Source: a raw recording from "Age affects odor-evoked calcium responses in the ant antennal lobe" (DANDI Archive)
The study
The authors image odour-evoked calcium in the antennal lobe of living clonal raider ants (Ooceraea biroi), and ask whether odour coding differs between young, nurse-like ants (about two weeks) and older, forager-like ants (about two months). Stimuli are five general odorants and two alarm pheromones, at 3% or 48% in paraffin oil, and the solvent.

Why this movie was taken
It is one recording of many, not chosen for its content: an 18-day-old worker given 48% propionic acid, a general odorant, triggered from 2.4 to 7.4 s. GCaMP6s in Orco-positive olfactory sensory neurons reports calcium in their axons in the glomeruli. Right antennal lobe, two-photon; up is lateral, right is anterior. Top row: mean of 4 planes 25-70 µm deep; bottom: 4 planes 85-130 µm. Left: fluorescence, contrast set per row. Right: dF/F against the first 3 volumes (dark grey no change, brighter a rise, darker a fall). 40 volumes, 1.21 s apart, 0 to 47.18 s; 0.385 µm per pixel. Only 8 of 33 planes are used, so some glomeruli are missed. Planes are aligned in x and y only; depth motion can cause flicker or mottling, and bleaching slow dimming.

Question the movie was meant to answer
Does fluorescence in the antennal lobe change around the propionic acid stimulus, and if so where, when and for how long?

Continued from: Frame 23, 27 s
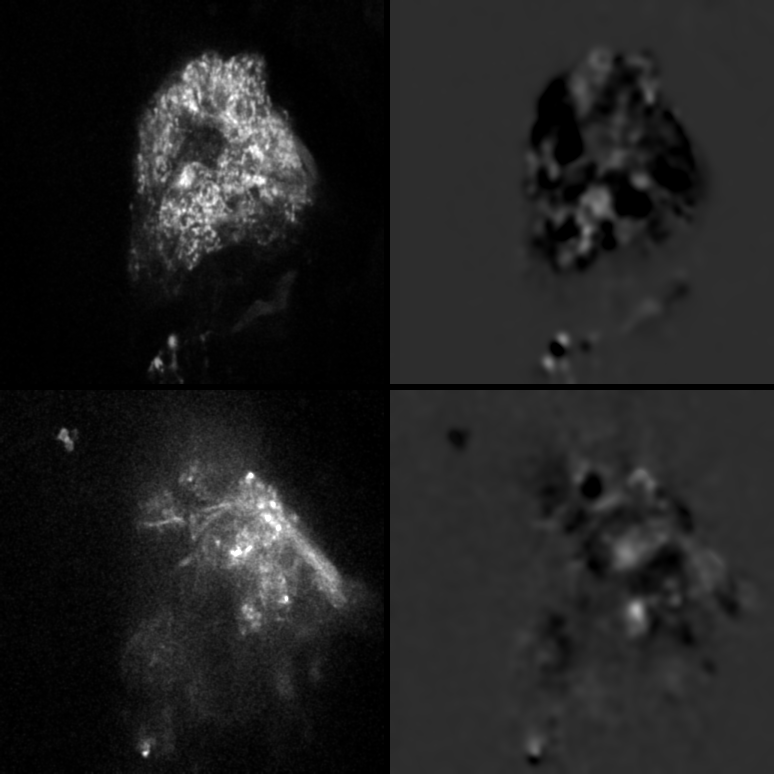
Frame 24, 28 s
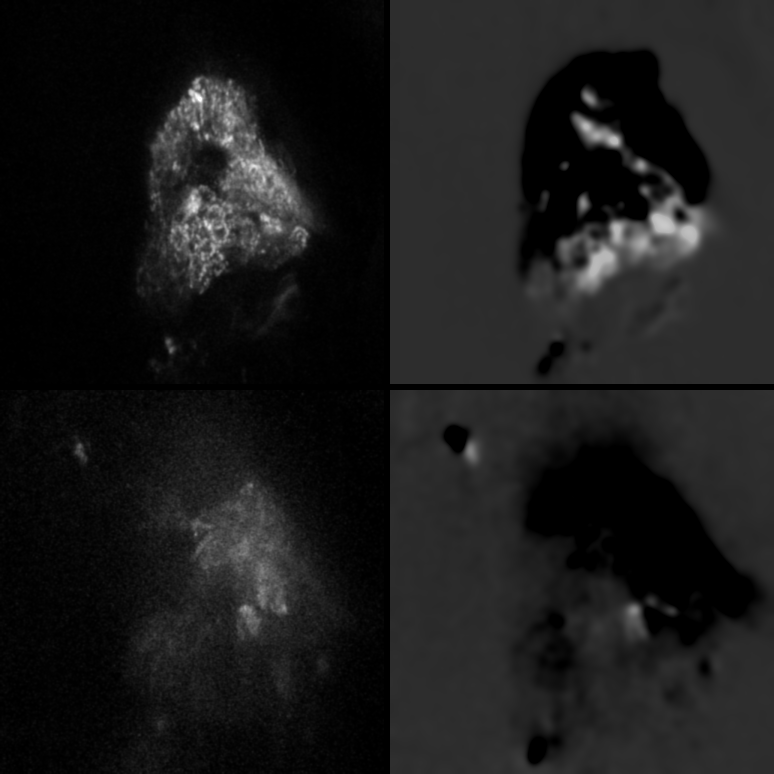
The antennal lobe is displaced far more than at any earlier time, so calcium cannot be read from most of its axons here, about 20 s after the valve closed. The shallow lobe, with its dim core, slides medially and somewhat anteriorly and shrinks in outline. dF/F therefore collapses laterally, where tissue has left, and brightens along the medial border, where ring-like glomeruli now occupy formerly empty space. That bright band is not an odour response.

Deeper, the nerve bundle and fibres vanish and the glomeruli blur, so they have probably left the imaged depths too. Silenced axons would dim without moving the lobe. The isolated structure also shifts medially and anteriorly, but structures medial to the lobe barely move, which suggests tilting or deformation that in-plane alignment did not correct. A strong muscle contraction or whole-body movement by the ant is a likely cause.

The medial glomerulus keeps a narrower rise almost in place but loses its crisp texture, so persistence there no longer argues for sustained calcium.

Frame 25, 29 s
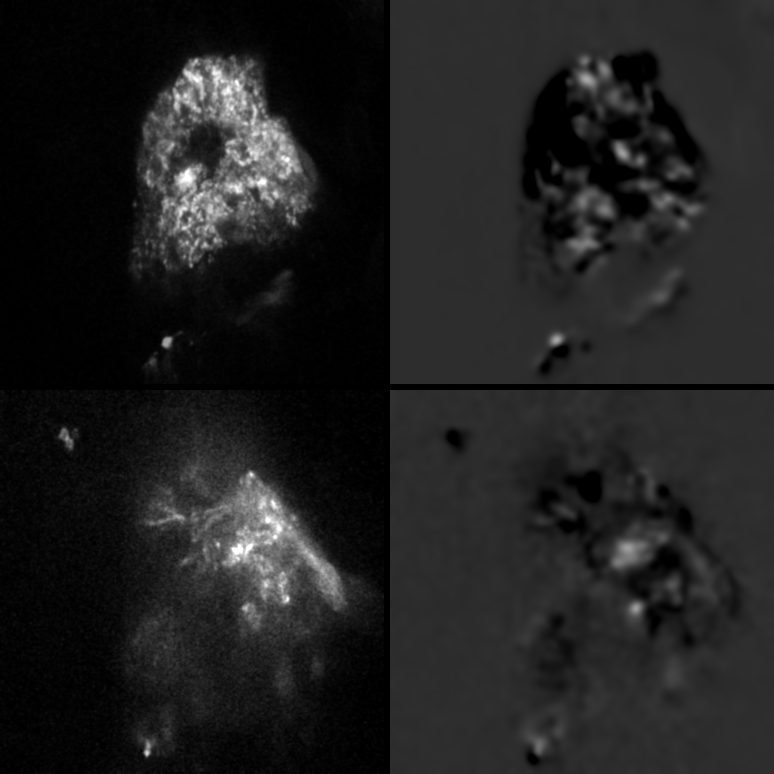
The antennal lobe springs back within one volume, and the shallow axons resume much the same partly suppressed level, near 86% of baseline, about 22 s after the valve closed. The lobe and its dim core return laterally, the bright medial band breaks up, and deeper the nerve bundle, posterolateral fibres and crisp glomeruli reappear. So fast a recovery of anatomy shows that the axons had been displaced, not damaged or bleached, and suggests that a brief contraction by the ant relaxed, letting the tissue recoil.

The shallow lobe keeps dark posterolateral and anterior margins. The anterior one is lighter than before the displacement, consistent with slow recovery of its resting calcium, while the posterolateral one is at least as dark. Incomplete recoil also contributes: ring-like glomeruli look coarser, and a labelled spot medial to the lobe becomes compact and bright, so depth or tilt still differs from baseline.

The central deep cluster brightens again as the deep anatomy returns, which supports displacement over renewed calcium entry. The medial glomerulus stays above baseline as a small, compact spot, but whether that reflects calcium or position remains unresolved.

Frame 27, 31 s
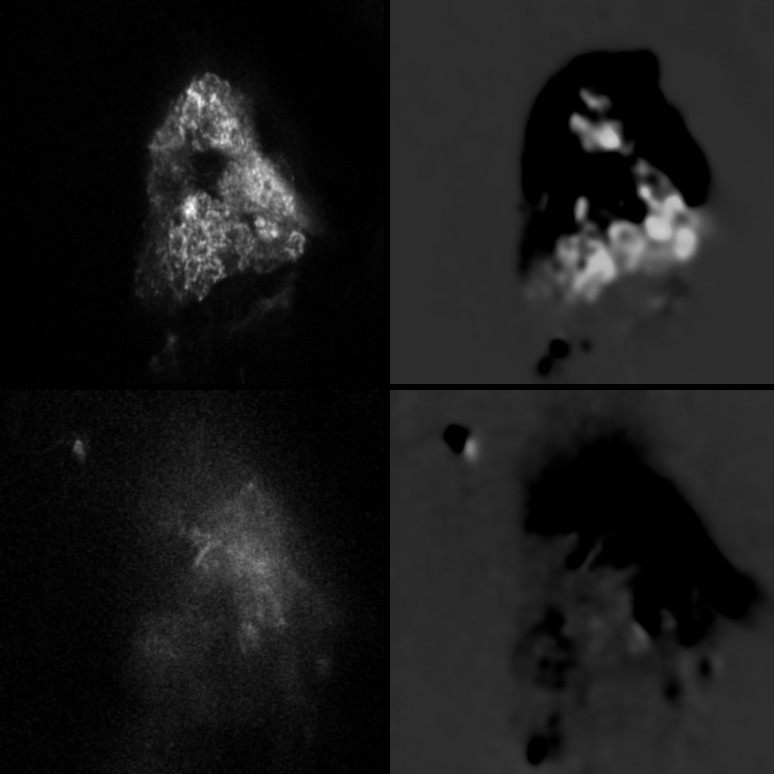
The antennal lobe first settles further, then is thrown out of place again, which interrupts the slow recovery of the shallow axons about 24 s after the valve closed. At 30 s the lobe is at about 88% of baseline, with anterior glomeruli also near 88% and posterolateral ones still below two thirds. The mottling weakens, a ring-like glomerulus sharpens posterior to the dim core, and the central deep cluster loses most of its rise. That loss, as the tissue nears its starting position, again favours displacement over calcium. The medial glomerulus keeps its small rise, so it remains unresolved.

One volume later the lobe shrinks in outline and slides medially, much as at 28 s, so calcium cannot be read. Rounded glomeruli now fill formerly empty space along its medial border, so their strong dF/F rise is not evidence of calcium entry. Deeper, the nerve bundle and most fibres fade into blur, and the isolated structure shifts medially and anteriorly. This time the labelled spots medial to the lobe are also mostly lost.

The similar path about 3.6 s after the first large shift suggests the ant is making repeated contractions, rather than the single one I proposed.

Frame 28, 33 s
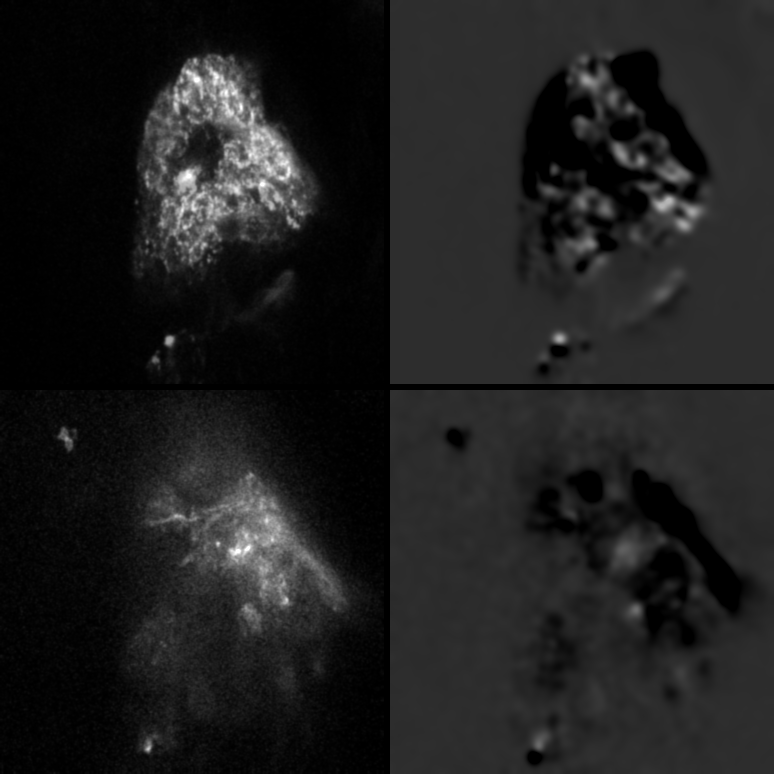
The antennal lobe recoils within one volume, as it did at 29 s, and the axons become readable again, though imperfectly, about 25 s after the valve closed. The shallow lobe widens laterally and its ring-like glomeruli resolve again, while the bright medial band breaks into fine light and dark patches. Deeper, the nerve bundle, a thin posterolateral fibre and crisp glomeruli return. The axons are therefore intact, and a muscle contraction has probably relaxed.

The tissue has not regained its baseline shape. The lobe's posterolateral and anterior margins are dark, and the nerve bundle leaves a sharp dark band, yet labelled spots medial to the lobe now sit lateral to where they began. These opposite offsets point to deformation or tilt, not one uniform slide. The shallow level, about 80% of baseline, is below its value before this displacement, so it cannot be taken as renewed suppression of the terminals.

The central deep cluster brightens again as the deep anatomy returns, which repeats the 29 s pattern and favours displacement. The medial glomerulus moves back laterally with a small rise at its edge, which position alone could produce.

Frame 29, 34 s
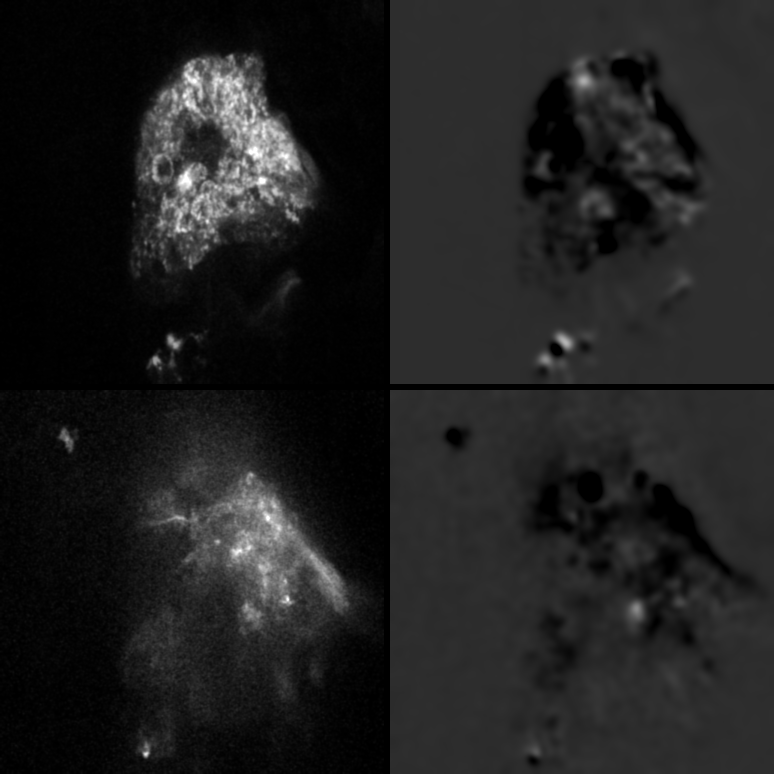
The antennal lobe keeps settling after its recoil, and with position restored the anterior shallow terminals prove largely recovered about 26 s after the valve closed. They are back to about 94% of baseline, from 88% at the comparable step at 30 s, so resting calcium has probably continued to refill there. Posterolateral and central glomeruli lag, at about 58 to 75%. The anterolateral tip fills out, the dark anterior margin thins and the mottling weakens. A ring-like glomerulus again sharpens posterior to the dim core, so nearly the same depth has probably returned. Deeper, the nerve bundle's dark band narrows and its distal end nears baseline. The slower settling fits tissue relaxing after a contraction.

The central deep cluster loses most of its rise as its surroundings recover, again as at 30 s, so displacement explains it better than calcium. The medial glomerulus instead keeps a compact rise as the nearby bundle recovers. Sustained calcium there remains possible, but the isolated structure stays dark, so the tissue is not fully back at its baseline position.

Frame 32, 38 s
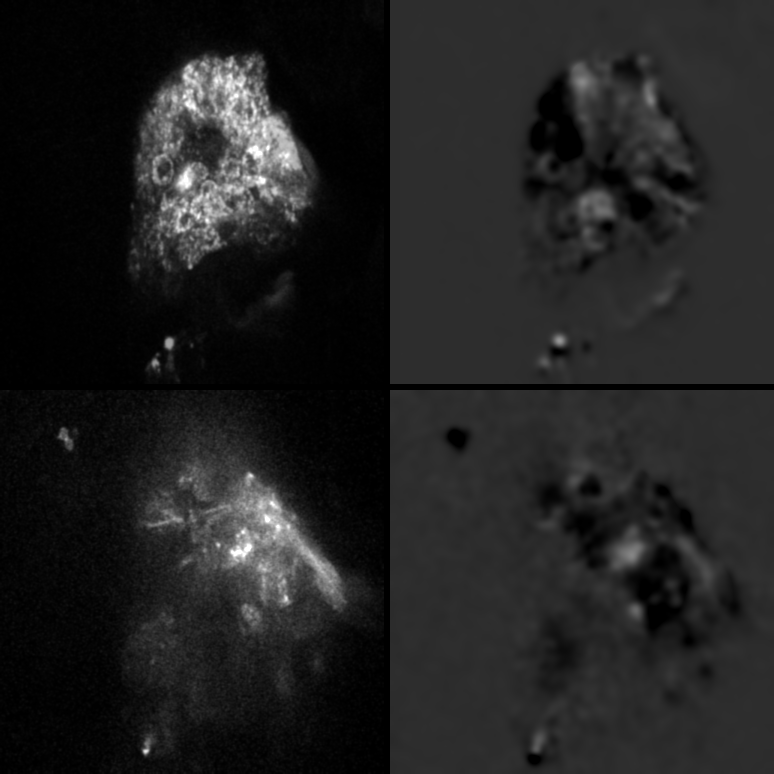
The shallow axon terminals return close to their resting level, about 30 s after the valve closed, and the antennal lobe escapes a third large displacement. The lobe reaches about 96% of baseline. Anterior glomeruli are slightly above it from 35 s, so their dark margin is gone, whereas posterolateral and central glomeruli are still at about 65 to 80%. A return to baseline shows that bleaching caused little of the earlier fall, and the unequal recovery suggests glomerulus-specific inhibition that wears off at different rates.

The two large contractions were about 3.6 s apart, but none follows here, so they were probably not a regular rhythm. A gradual depth shift continues: ring-like glomeruli sharpen medial to the core, the middle of the nerve bundle rises above baseline, and a single posterolateral fibre gives way to several radiating ones.

The central deep cluster brightens over three volumes while the glomeruli medial to it darken. This weakens my pairing of its brightness with large displacement, because it rises here as the bundle recovers. Spontaneous calcium is possible, but the newly visible fibres favour a depth change. The medial glomerulus's rise shrinks as its outline becomes ring-like, which weakens the case for sustained calcium there.

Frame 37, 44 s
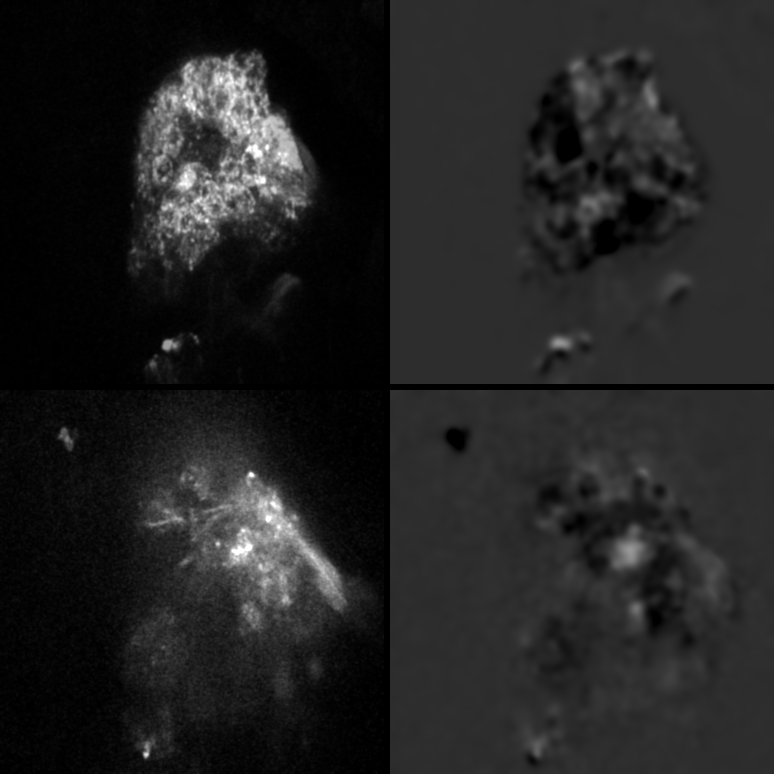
The shallow terminals hold near their resting level, at 96 to 98% of baseline, about 36 s after the valve closed, while the lobe rocks between nearby positions. Anterior glomeruli stay slightly above baseline and posterolateral ones climb slowly to about 80%, so the late recovery continues in the axons that lagged.

The central deep cluster fades from 39 to 41 s and brightens again by 42 s, when the darkened medial glomeruli and the strand medial to the lobe also resemble their state at 38 s. Calcium could fluctuate spontaneously, but a return of several structures together fits tissue revisiting the same depth. The gradual depth shift I proposed at 38 s was therefore at least partly reversible.

At 44 s ring-like glomeruli posterior to the dim core soften, the shallow lobe's medial margin darkens abruptly, and the medial strand shortens. Deeper, the medial darkening shrinks while the cluster stays bright, so these regions do not move as one rigid block. The medial glomerulus keeps only a small, variable rise and loses its ring-like outline, leaving calcium and position unresolved there.

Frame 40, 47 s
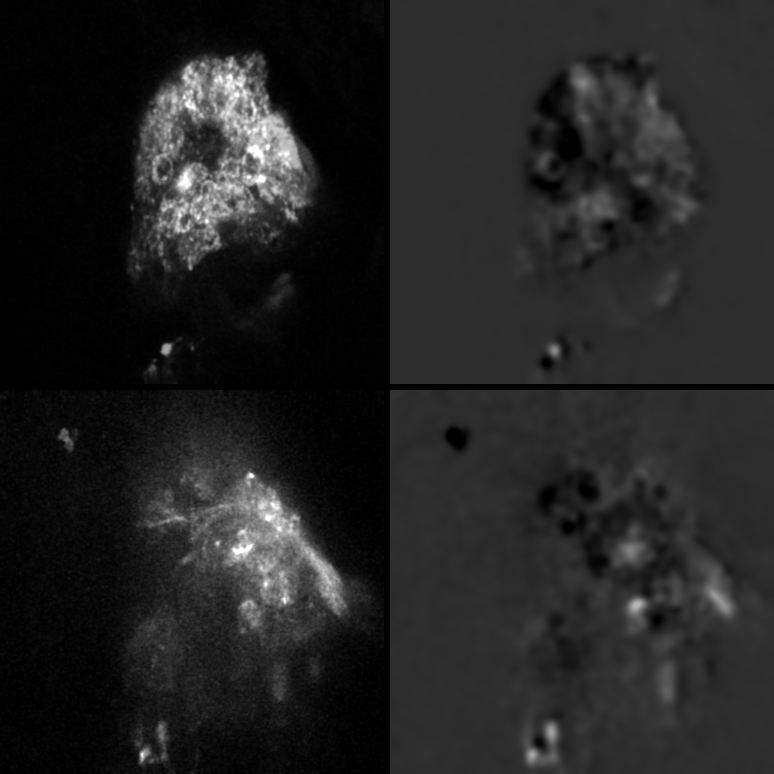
The shallow axon terminals are back at their resting level by the end, nearly 40 s after the valve closed, so the long fall that followed propionic acid was reversible. The lobe averages 100% of baseline, with anterior glomeruli about 10% above it and posterolateral and central ones at 70 to 90%. Bleaching could not recover in this way, and slow release from inhibition probably could.

The lobe keeps rocking. The shallow medial margin recovers at 45 s, darkens at 46 s and largely recovers at 47 s, while the medial strand lengthens, shortens and lengthens again. The 44 s darkening was therefore one phase of a reversible movement, perhaps a faster rhythm such as haemolymph pumping sampled too slowly.

At 47 s labelled structures far medial to the deep lobe come into view. The medial glomerulus brightens and rounds up as the distal nerve bundle gains a bright streak, so position explains its rise at least as well as calcium. The central cluster stays moderately raised.

This recording thus gives no convincing rise to propionic acid in these planes, but it does show a slow, patchy loss of signal after the odour, probably suppression of resting sensory input.

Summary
Orco-positive sensory neurons carry odour signals from the antenna to glomeruli in the antennal lobe. GCaMP6s reports calcium in their axon terminals, which drives transmitter release, so the signal is sensory input rather than lobe output. At 0 s the terminals were near rest.

During propionic acid (2.4 to 7.4 s) no rise clearly separated from movement; two posterolateral deep glomeruli brightened at 6 to 7 s, were lost at 8 s and partly returned at 10 s. The main event began as the odour ended. From about 8 s the shallow lobe dimmed smoothly, to 92% of baseline at 10 s and about 80% at 18 to 24 s. Some glomeruli fell to about 65% while neighbours stayed near rest. Recovery was under way by 25 s and nearly complete by 38 to 47 s, quicker in anterior than in posterolateral glomeruli. The likeliest reading is that the acid lowered resting calcium in selected sensory axons. The brain also rocked throughout, and at 28 and 31 s the lobe was thrown medially, by about 8 µm, then recoiled, so the axons were displaced, not damaged. Muscle contraction is the probable cause.

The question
Fluorescence does change around the stimulus, chiefly as a fall. It appears in the shallow planes from about 8 s (5 to 6 s after the trigger), is deepest at 18 to 24 s and lasts roughly 25 s. Three other propionic acid trials, one in this ant and two in others, show a similar fall; isopropanol, in this ant and in an older one, does not. The same areas of this ant's lobe fell most in both acid trials, the dimmed tissue kept its texture and place, and the lobe returned to baseline, which argues against bleaching or drift as the main cause. Depth motion still contributes, and no solvent trial was compared. A strong, widespread rise is unlikely, because isopropanol raised this ant's deep glomeruli nearly twofold. A weak rise is possible: the rim of a posterolateral deep glomerulus brightens in both acid trials. The late central and medial deep rises do not repeat and fit position. The 28 and 31 s frames show displacement, not activity. Unsampled glomeruli and any Orco-negative input remain untested.

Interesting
1. The shallow fall looks like odour-evoked suppression that spares some glomeruli. I am fairly confident that it follows propionic acid, less so of the mechanism. Inhibited receptors (known in flies [PMC5676773]), presynaptic inhibition by GABA (also known in flies [PMC4994068]) or acidified axons dimming a pH-sensitive indicator [PMC8660884] could each do it. Recording antennal spikes, blocking GABA receptors and imaging a pH reporter in the same axons, beside solvent trials, would separate them.

2. The lobe deforms rather than sliding rigidly at 28 and 31 s, about 3.6 s apart. Similar lurches also occur in isopropanol trials, so they need not belong to this odour. I am confident of the movement, not of its cause. Filming the ant or recording from muscle would test it.

3. Many shallow glomeruli appear as rings, suggesting that sensory terminals occupy the rim while unlabelled neurites fill the centre. I am moderately sure of the rings, less of the interpretation, since optical sectioning affects it. Co-labelling projection neurons and synapses, or electron microscopy, would test it.

